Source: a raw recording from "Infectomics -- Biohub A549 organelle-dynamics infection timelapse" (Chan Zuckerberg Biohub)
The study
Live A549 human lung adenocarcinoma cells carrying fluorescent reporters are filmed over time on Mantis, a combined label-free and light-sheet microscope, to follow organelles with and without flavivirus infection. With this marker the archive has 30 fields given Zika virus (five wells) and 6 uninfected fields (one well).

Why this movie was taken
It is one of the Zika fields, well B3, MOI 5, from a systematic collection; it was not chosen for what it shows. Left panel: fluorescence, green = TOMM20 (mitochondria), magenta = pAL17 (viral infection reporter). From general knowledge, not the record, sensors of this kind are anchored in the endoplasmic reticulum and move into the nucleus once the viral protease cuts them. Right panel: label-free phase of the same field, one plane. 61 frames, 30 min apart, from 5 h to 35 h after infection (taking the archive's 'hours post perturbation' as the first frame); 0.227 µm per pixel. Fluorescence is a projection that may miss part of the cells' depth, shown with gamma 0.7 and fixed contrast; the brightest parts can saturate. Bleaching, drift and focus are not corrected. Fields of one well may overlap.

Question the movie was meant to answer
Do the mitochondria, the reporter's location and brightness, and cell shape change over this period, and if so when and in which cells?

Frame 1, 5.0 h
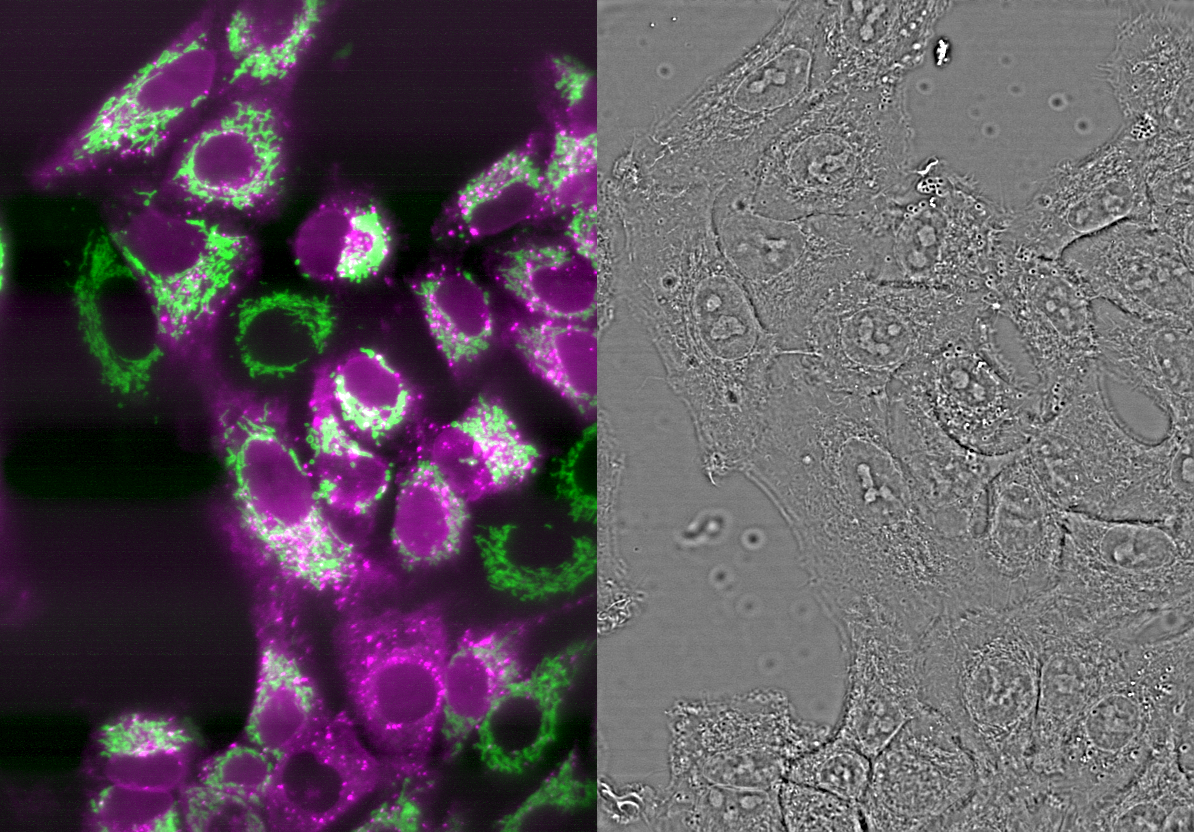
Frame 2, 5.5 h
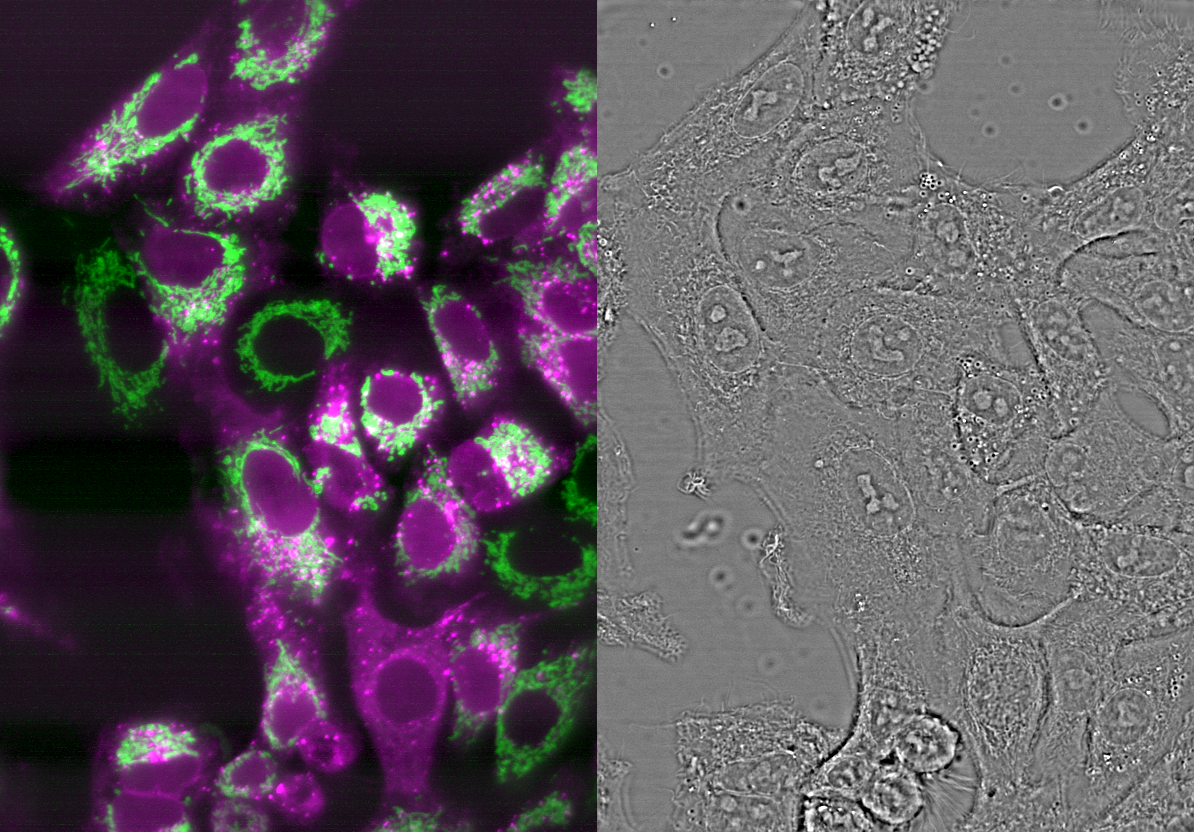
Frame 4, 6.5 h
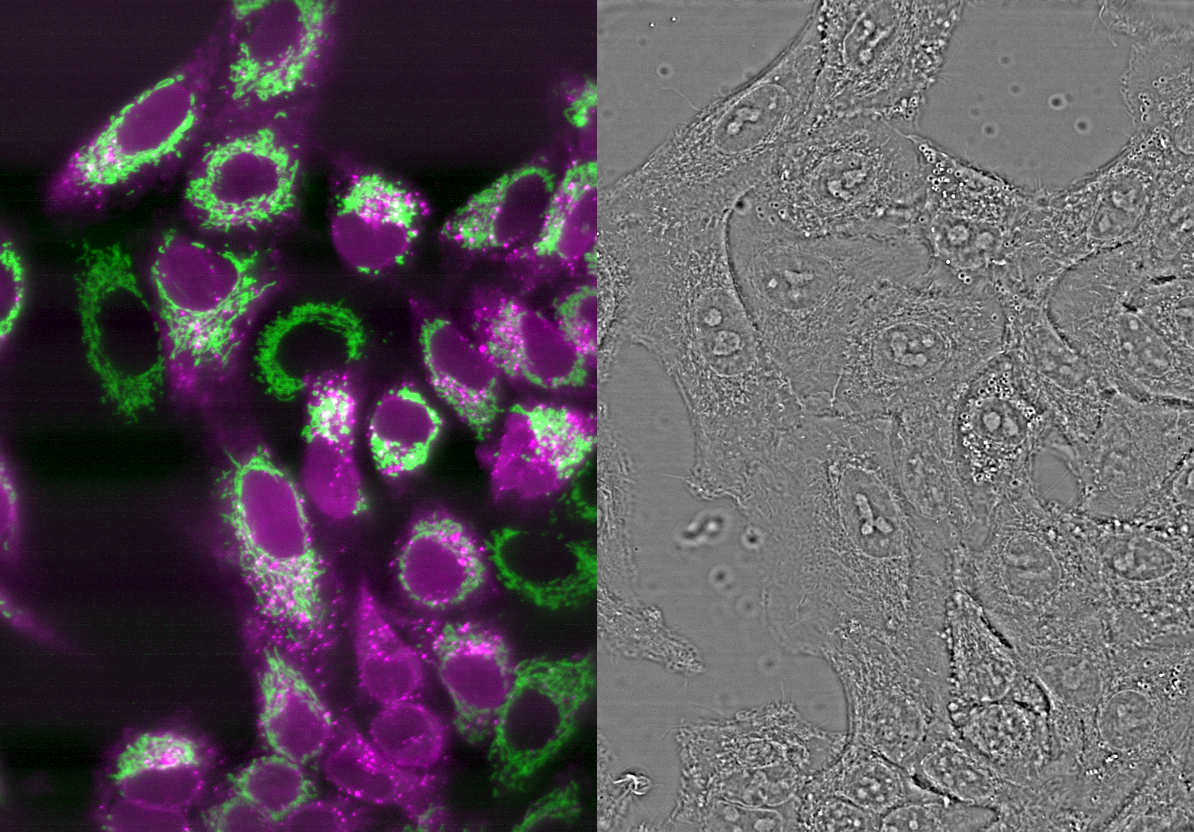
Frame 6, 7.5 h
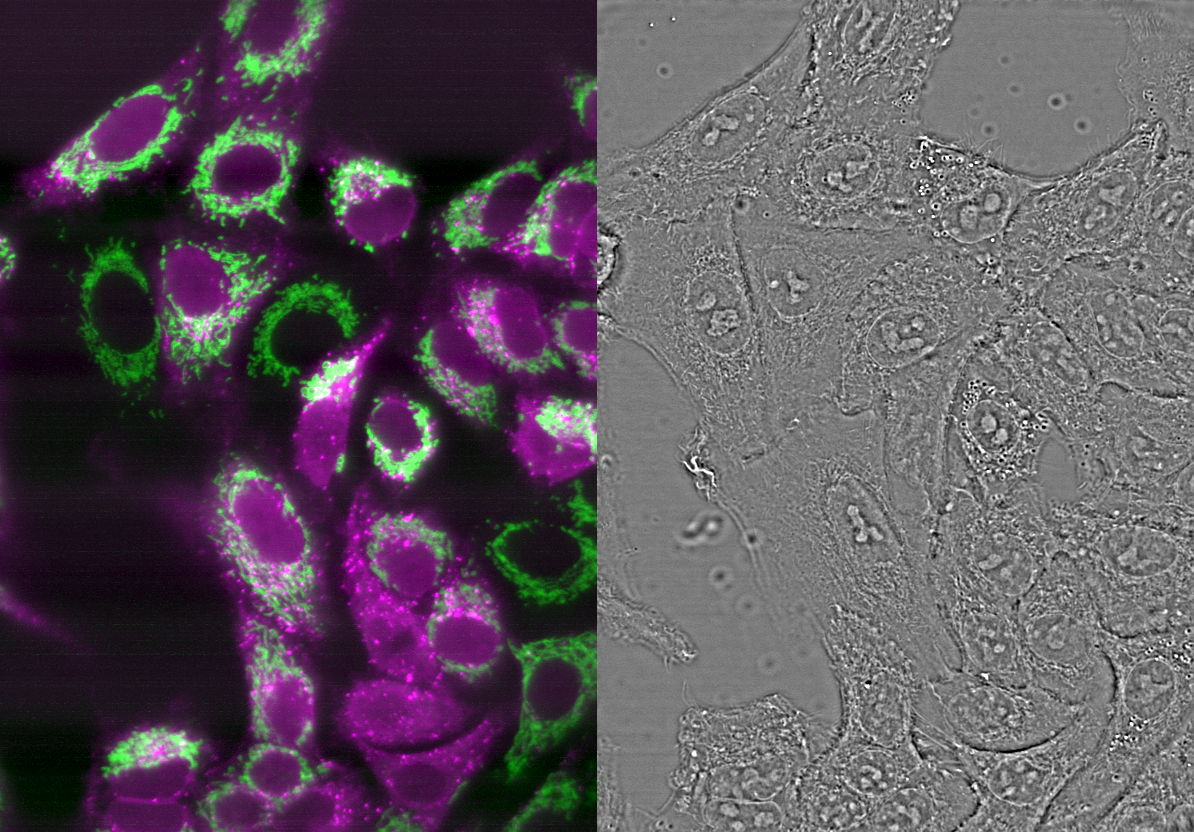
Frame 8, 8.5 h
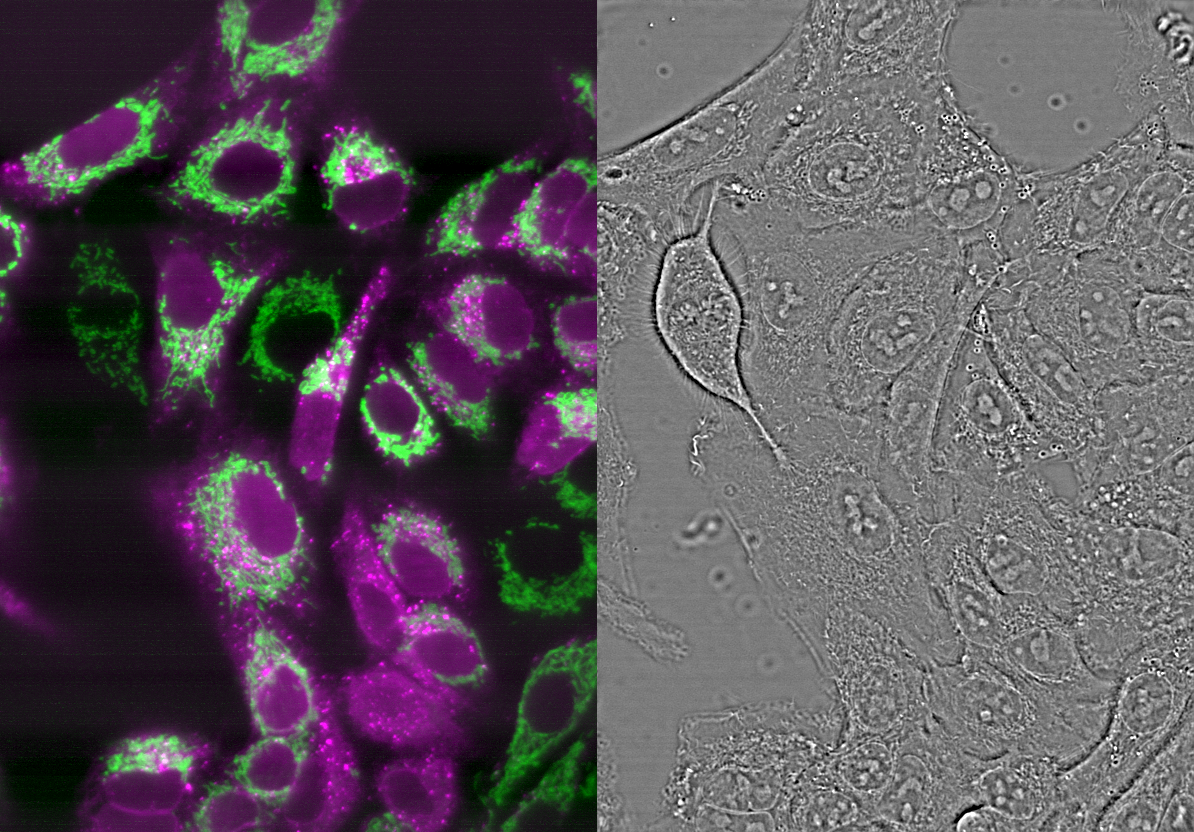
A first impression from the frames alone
Reporter-rich, TOMM20-poor cells do not translocate the reporter in 30 h. The cells with strong pAL17 and little TOMM20 keep a dark nucleus with a bright rim to the end, while many neighbours carrying both reporters fill their nuclei. The association looks nearly complete in this field, although some lower cells with both reporters also stay reporter-poor. Possible explanations (inference): a subclone that resists or escapes infection, sensor expression too high for the protease to cut visibly, or a different sensor integration. Shared descent from the early dividing cells would make this one lineage rather than many independent cells. It decides whether a dark nucleus can be read as uninfected.

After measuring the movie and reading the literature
Cells lacking the mitochondrial tag can report infection
In one field, four neighbouring cells with the infection sensor but almost no mitochondrial tag never moved the sensor into the nucleus, yet 6 of 10 such cells found in two other infected wells did, so lacking the tag does not by itself stop the sensor.

What cannot be tested comes first: nothing here stains for virus, so whether any dark-nucleus cell is uninfected, resistant or carries an uncuttable sensor is unknown.

A549 cells in this set carry a mitochondrial tag (TOMM20) and a sensor expected to leave the ER for the nucleus when the Zika protease cuts it. The first reader saw that cells with sensor but hardly any tag never moved it.

In this field that is real for 0 of 4 cells, which follow divisions of two adjacent mothers at 5.5-6 h. Their nuclei stay at about 0.26-0.56 of the perinuclear rim; one cell's two daughters end at 0.51-0.61. Filled nuclei in the same field read 0.86-1.06, so the measure sees translocation. A late upward drift, including a rise in one daughter's nuclear signal from 88 to 116, means slight late cleavage is possible. The association is weak: 0 of 3 against 11 of 18 tagged cells at 28.5 h (p=0.09; 0.23 if two marginal cells are dropped).

The general rule fails. In wells A4 and B2, 6 of 10 tag-poor cells (3 of 5 lineages) fill their nuclei, among them two A4 sister pairs. The other four, two dim A4 pairs, stay dark. Pooled, 6 of 14 tag-poor cells fill against 11 of 18 tagged B3 cells (p=0.48), so a lower rate is neither shown nor excluded.

Against this reading: B3 differs from tag-poor cells elsewhere at p=0.085 by cell (0.43 by lineage); the filling cells are dimmer in reporter; some show faint mitochondria, and the green measurement could not separate tag-low from tag-null. A strict claim about cells with no tag at all therefore remains open. Overload is less likely, since a far brighter tagged B2 nucleus fills.

Two of the four B3 cells die with dark nuclei. This does not show they were infected; control death rates were not scored.

Could the data handling produce it? Projection adds light from above and below the nucleus, which raises N/rim: one of 17 uninfected nuclei passes the cut. It could mask weak filling but would not darken a filled nucleus, and the filled A4 and B2 nuclei rise over time from 0.5-0.7 while their cytoplasm empties. Bleaching lowers late signal. Limited depth could hide dim mitochondria. One field of a well and hand-picked cells limit the counts.

No paper accompanies the record. FlavER (PMC9640912) uses the same principle; what is left as new is one small dark-nucleus group. The practical result is negative: missing TOMM20 signal alone is no reason to exclude a cell from infection scoring.

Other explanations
(1) Too much sensor to cut visibly. Against: a bright TOMM20-positive B2 cell at f20 has N 970, ratio 1.00; two B2 cells have rim 814 and 919 at f1 (the f20 cell may be one of them, not tracked). These are few cells, all TOMM20-positive. About 7%. (2) Heritable resistance or an uncuttable or NLS-less sensor in this lineage: not excluded; needs staining and sequencing. About 25%, overlapping the main explanation. (3) Infected but uncut: 2 of 4 cells die with dark nuclei. Cause of death unmeasured, control death rate not scored. About 15%, overlapping (2). (4) Imaging artefact: see full report; under 3%. (5) Uncut baseline: 15 of 17 uninfected A2 nuclei give 0.27-0.76, but one gives 0.80 and one 0.97 (bright reporter over the nucleus), so the 0.85 cut has 1 false positive in 17 and a low ratio does not prove absence of infection.

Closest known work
Nearest, opened: PMC9640912 (passages only), FlavER: ER-anchored NLS reporter released by flavivirus protease; DENV time-lapse in stable U2OS cells, onset about 8 h, half-maximum about 14 h, mock cells flat. Same readout principle; differs in virus and cell; the passages report no lineage or second-marker link. Left as new: only that four cells in one field stayed dark, a small descriptive case. PMC12336820 (opened, passages): protease-activity reporter for substrate determinants; no lineage result there. PMC7381349 (search result only): organelles in Zika infection. Two further searches found nothing on co-transgene status predicting translocation.

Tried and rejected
Generality tested in other wells: contradicted. Sampled A3, B4 and A2 for more TOMM20-poor cells: none clear. Gain-5 green in B3: only faint haze; the numeric green test was inconclusive. High expression: a bright B2 nucleus fills. Dark counter-cases in A4: pair R and top pair (by eye only). Discs that missed the nucleus or caught its edge, not used: A4 P1 f1-13, P2 f41, Q f25, f45, f49, R1 f61 (0.79) and R2 f61 (0.88). No automatic segmentation; not all 30 Zika fields were available.

